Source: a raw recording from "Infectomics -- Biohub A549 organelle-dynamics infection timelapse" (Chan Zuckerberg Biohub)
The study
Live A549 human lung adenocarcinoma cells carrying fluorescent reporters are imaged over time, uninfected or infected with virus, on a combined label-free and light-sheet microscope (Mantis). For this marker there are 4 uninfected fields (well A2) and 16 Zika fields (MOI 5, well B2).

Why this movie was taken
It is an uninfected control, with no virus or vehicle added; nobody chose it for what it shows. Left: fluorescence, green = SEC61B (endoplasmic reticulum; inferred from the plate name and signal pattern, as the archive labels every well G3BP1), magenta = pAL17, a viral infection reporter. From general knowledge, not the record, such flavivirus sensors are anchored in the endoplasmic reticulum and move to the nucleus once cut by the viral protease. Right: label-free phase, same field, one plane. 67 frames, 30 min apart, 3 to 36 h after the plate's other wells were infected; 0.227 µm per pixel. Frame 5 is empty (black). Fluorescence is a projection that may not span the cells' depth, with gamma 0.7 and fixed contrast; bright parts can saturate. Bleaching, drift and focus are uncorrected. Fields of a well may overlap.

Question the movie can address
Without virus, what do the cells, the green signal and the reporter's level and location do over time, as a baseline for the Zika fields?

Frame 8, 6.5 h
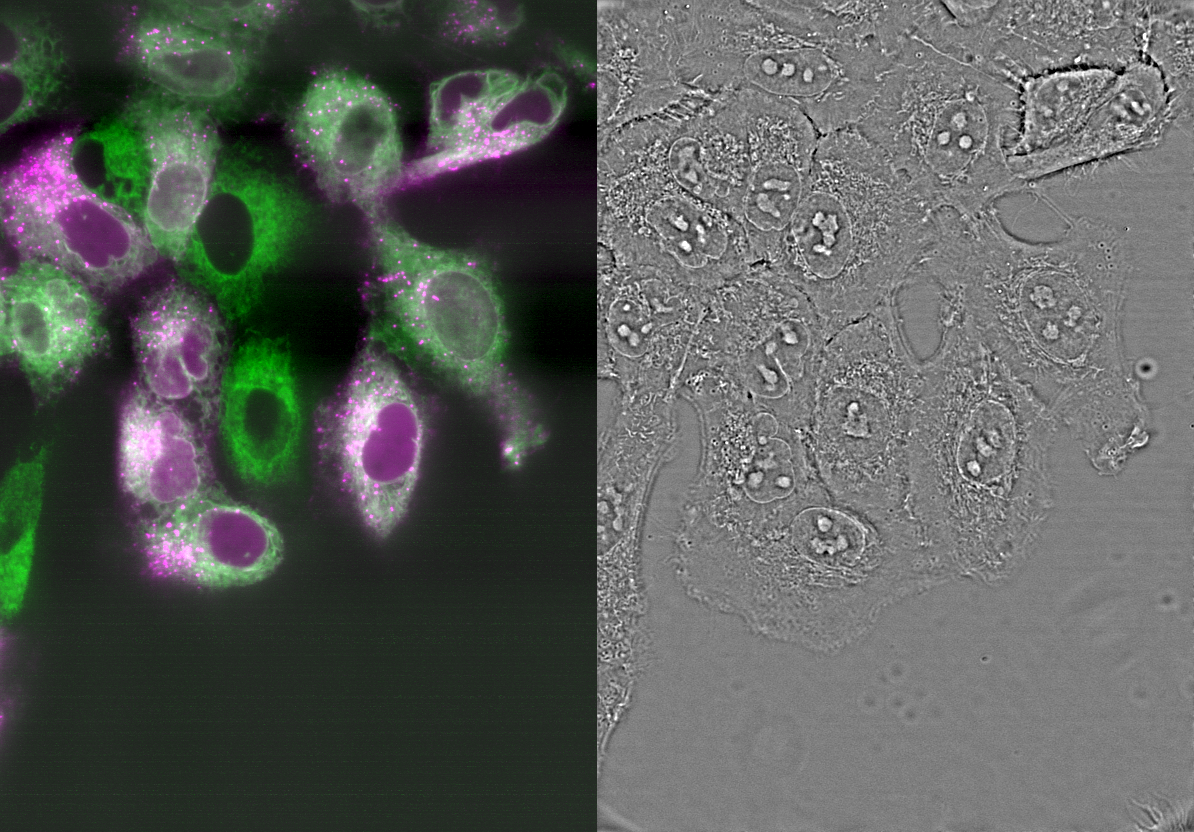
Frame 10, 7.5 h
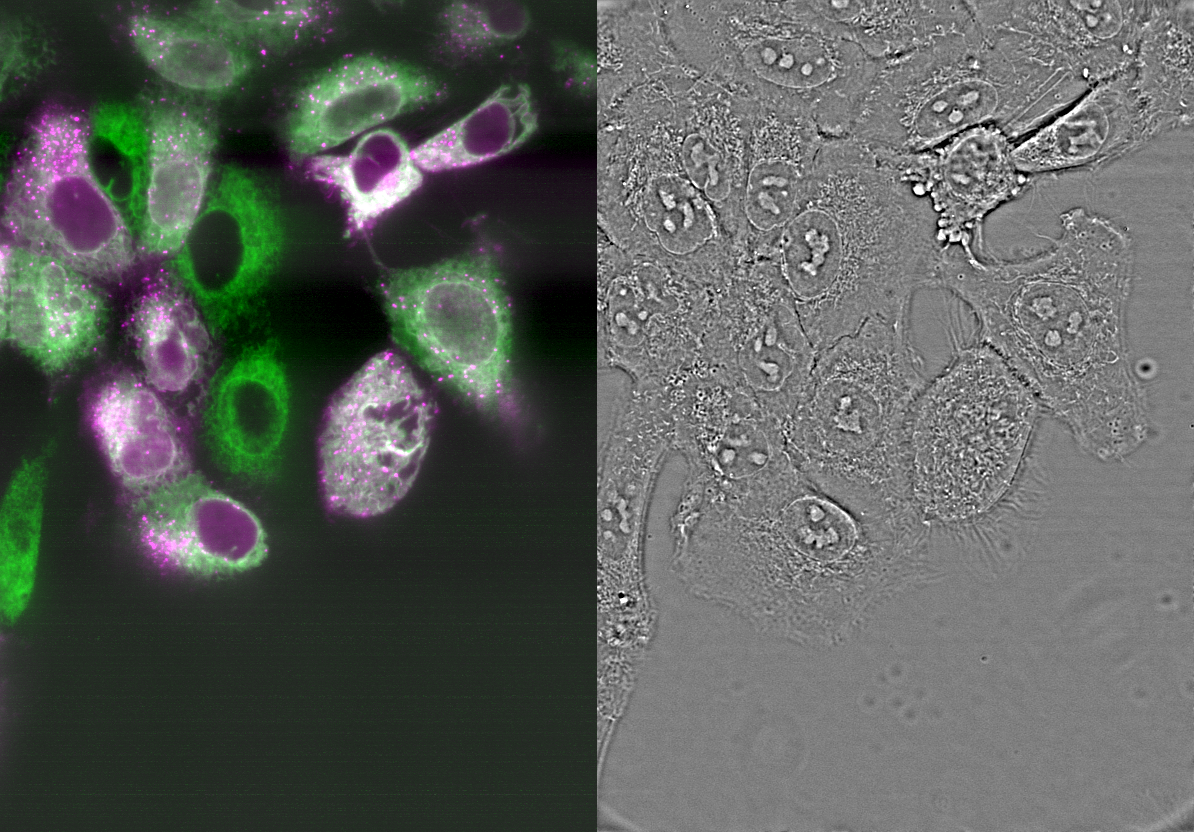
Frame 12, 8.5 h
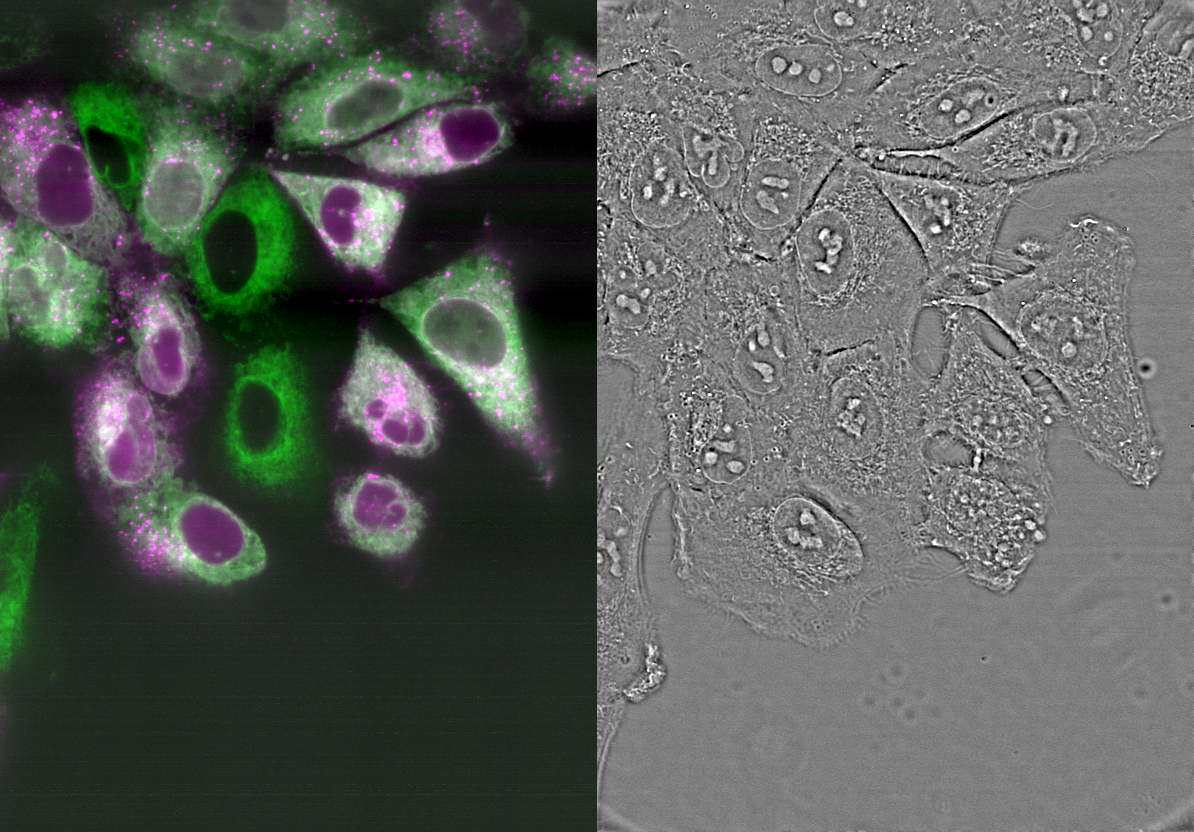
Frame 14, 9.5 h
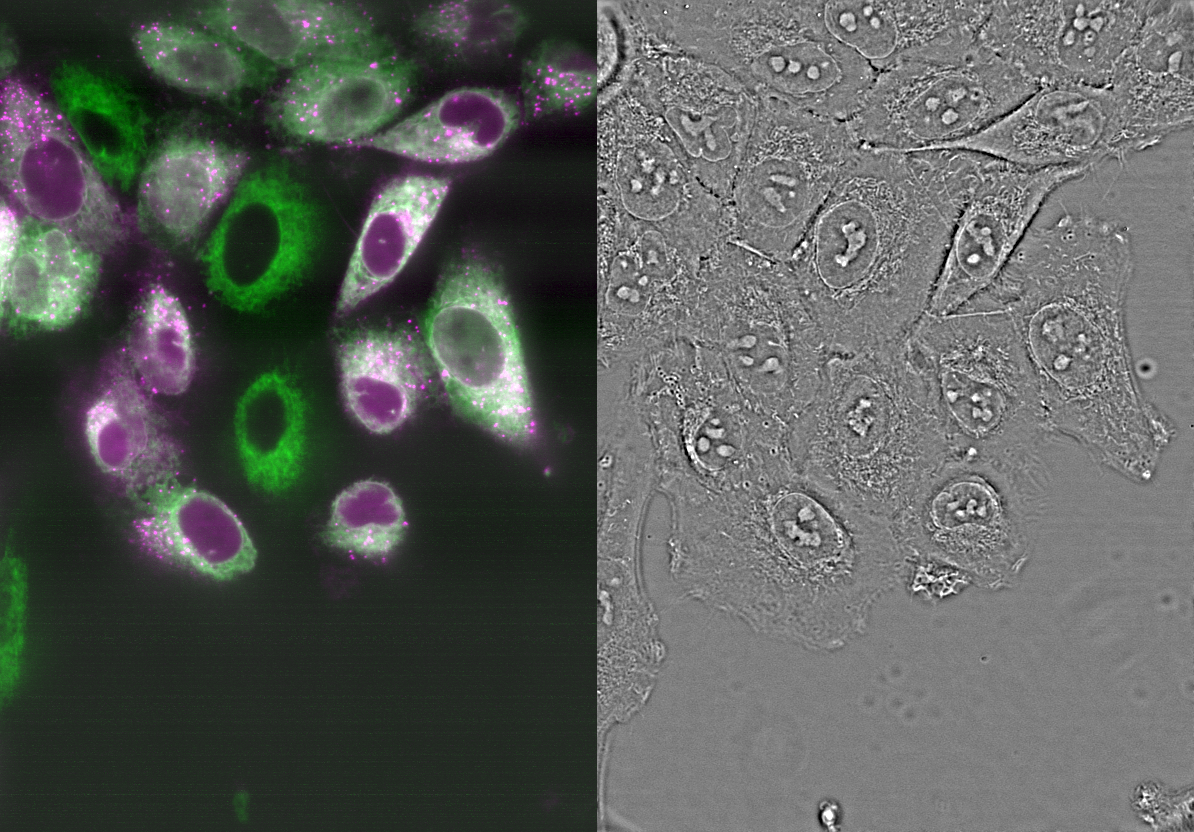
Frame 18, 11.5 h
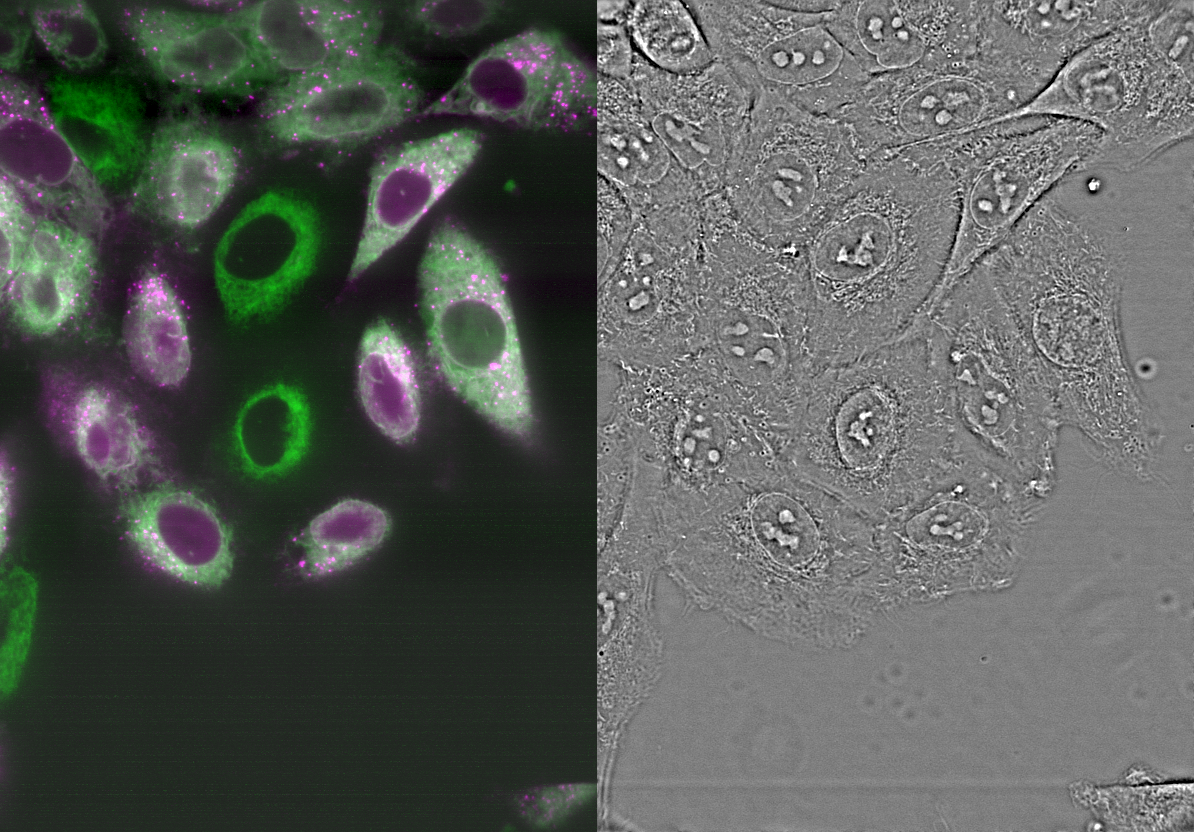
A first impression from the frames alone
Daughters keep the mother's nuclear pAL17 state, even though envelope breakdown mixes the nuclear pool. Seen: mothers with filled nuclei lose the pool at breakdown (7.5 and 15.0 h), and their daughters refill it at 8.5 and 16.5 h. Greyish mothers give greyish daughters (right-hand cell 12.0-13.5 h, top cell 20.0-23.0 h). SEC61B-dominant mothers give dark daughters (14.5, 19.0 and 32.5 h). Noted nucleus-to-cytoplasm ratios for the edge cell are 0.6 before and 0.7 after division. Established: a soluble, importable protein is re-imported once envelopes close, while an ER-anchored one is not. Inference: each lineage carries a set fraction of untethered reporter, perhaps from its integration site, a truncated reporter or a host-protease cleavage rate. These would predict false-positive lineages in the Zika fields that look like infected clusters.

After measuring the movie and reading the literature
Daughter nuclei regain near-mother levels of uncleaved sensor
In 11 divisions of uninfected lung cells, the background of virus sensor measured in the nucleus ended near the mother's level in 18 of 22 daughters, but most 'grey' and all 'dark' examples cannot count as evidence, because overlying membrane hides the nucleus or the cell carries almost no sensor.

What cannot be settled comes first. A heritable 'set fraction' needs a second generation, 3D images and sorted clones with blots, and none are available here. Daughters were followed for hours, at most about a day, in one well.

What is seen: some uninfected A549 nuclei hold a red excess of 0.3-0.5 of the cytoplasmic level beyond what overlying ER explains. In the two edge cells timed through division the pool disappears and is back one hour after metaphase or sooner. In all 11 reporter-positive divisions tracked, with no measurement excluded, 18 of 22 daughters lie within 0.1 of the mother, and mother and daughter mean correlate at 0.96. Neighbouring nuclei do not correlate.

What counts against it: restricting to measurements with little ER haze leaves 7 divisions and 9 of 14 daughters within 0.1 (r = 0.91). Among filled mothers at low haze, 6 divisions give r = 0.86, and the mean difference, 0.040, is only about half the shuffled 0.075. Haze itself is inherited (r = 0.96), although excess still correlates at 0.88 after regressing it out. The first edge cell's daughters differ, 0.22 and 0.34 at frame 59, and an undivided mother drifts from 0.60 to 0.37. So the level is neither fixed nor always equal in sisters.

Of the reader's seven examples, the two filled edge cells and the low top cell stand. The right-hand grey cell is too hazy to class. The three SEC61B-dominant cells carry almost no reporter, so their dark daughters say nothing. Grey is not a state by itself: one daughter of the second edge cell turns purple, grey and purple without dividing, as overlying ER comes and goes.

The ordinary account is preferred at 0.7: shared cytoplasm, dilution at mitosis, re-import on resealing. That the pool is soluble, and why cells differ, is inference. Sisters matching after division is expected from partitioning (PMC6418128).

As a Zika baseline, late false positives are unlikely by a high cutoff: no uninfected detection exceeds 0.75 (1,121), while the top tenth of late Zika nuclei reads 2.75-4.5. Not every Zika nucleus does (late median 0.16), and at frames 20 and 32 the 90th percentile is 0.58, overlapping the baseline. Each cell's own change over time is safer. FlavER already normalises nuclear reporter to nuclear ER signal (PMC9640912), and an A549 Zika sensor study used single-cell clones (PMC5850402). The record reports none of this. What is left as new is a small lineage measurement.

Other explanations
1) Wholly optical (thickness, overlying ER, projection). FOR: haze inherited r = 0.96 and anticorrelated with excess; one nucleus changes colour class without dividing. AGAINST: r = 0.86 among filled, low-haze divisions (6, p = 0.03); top cell and q1 have equal haze (0.25) but excess -0.04 and 0.33. As whole story 0.15; as a contributor to 'grey', shown in 1 nucleus and likely elsewhere.
2) Heritable set fraction (integration site, truncated reporter, host protease). FOR: lineage correlation. AGAINST: drift and sister differences; no second generation, clone or blot. 0.1, not excluded.
3) Bleed-through or autofluorescence. AGAINST: strongly green cells with almost no reporter have near-black red nuclei. 0.02.
4) Shared neighbourhood or illumination. AGAINST: neighbour r about 0. 0.03.

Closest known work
Nearest: PMC9640912 (passages opened), FlavER, an ER-anchored NLS reporter with an ER marker. Same: nuclear reporter is divided by nuclear ER signal to correct non-specific nuclear fluorescence, so the haze problem is known; mock cells show no rise. Differs: U2OS; passages read report no uninfected cell-to-cell background, mitosis or lineage.
PMC5850402 (passages opened): Zika NLS-GFP reporter in A549 single-cell clones; mock cells cytoplasmic, no translocation. Differs: clones; no lineage background in passages read.
PMC6418128 (passages opened): sisters share reporter level just after division through partitioning, and mean transcription passes from mother to daughter. Same principle; mouse stem cells, levels not nuclear ratio.
PMC12336820 (passages opened): related reporter, nothing on lineage in passages read.
PMC7851548: tried, not in the open collection.
Left as new: only a measured mother-daughter match of the uninfected nuclear background of such a sensor, in 11 divisions of one well.

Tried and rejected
Raw red N/C alone: inflated by overlying ER. SEC61B-dominant cells as a 'dark' class: no reporter. A check returned nothing and was repeated. A check left out poor contours but also some usable low readings (e.g. q2 daughter, frame 33); a check restores all. The every-frame re-run (6 divisions) gave r = 0.96. The frame-19 metaphase hole landed off the cell, not used; the first edge cell's own hole was not measured.
False-positive test against Zika: uninfected maximum 0.75 in 1,121 detections (cells recur; detections not individually checked), 99th percentile 0.44-0.54. Zika frames 44-67: median 0.16, 90th percentile 2.75. Zika frames 20 and 32: 90th percentile only 0.58, so early weak positives overlap the baseline.
Projection check: the archive's projection can fold ER lying above or below into the nucleus and did so in at least one daughter; it can make a filled nucleus look grey. It is unlikely to create the red excess of filled nuclei, where green is low. The fluorescence is not 3D here, so this is not fully excluded.

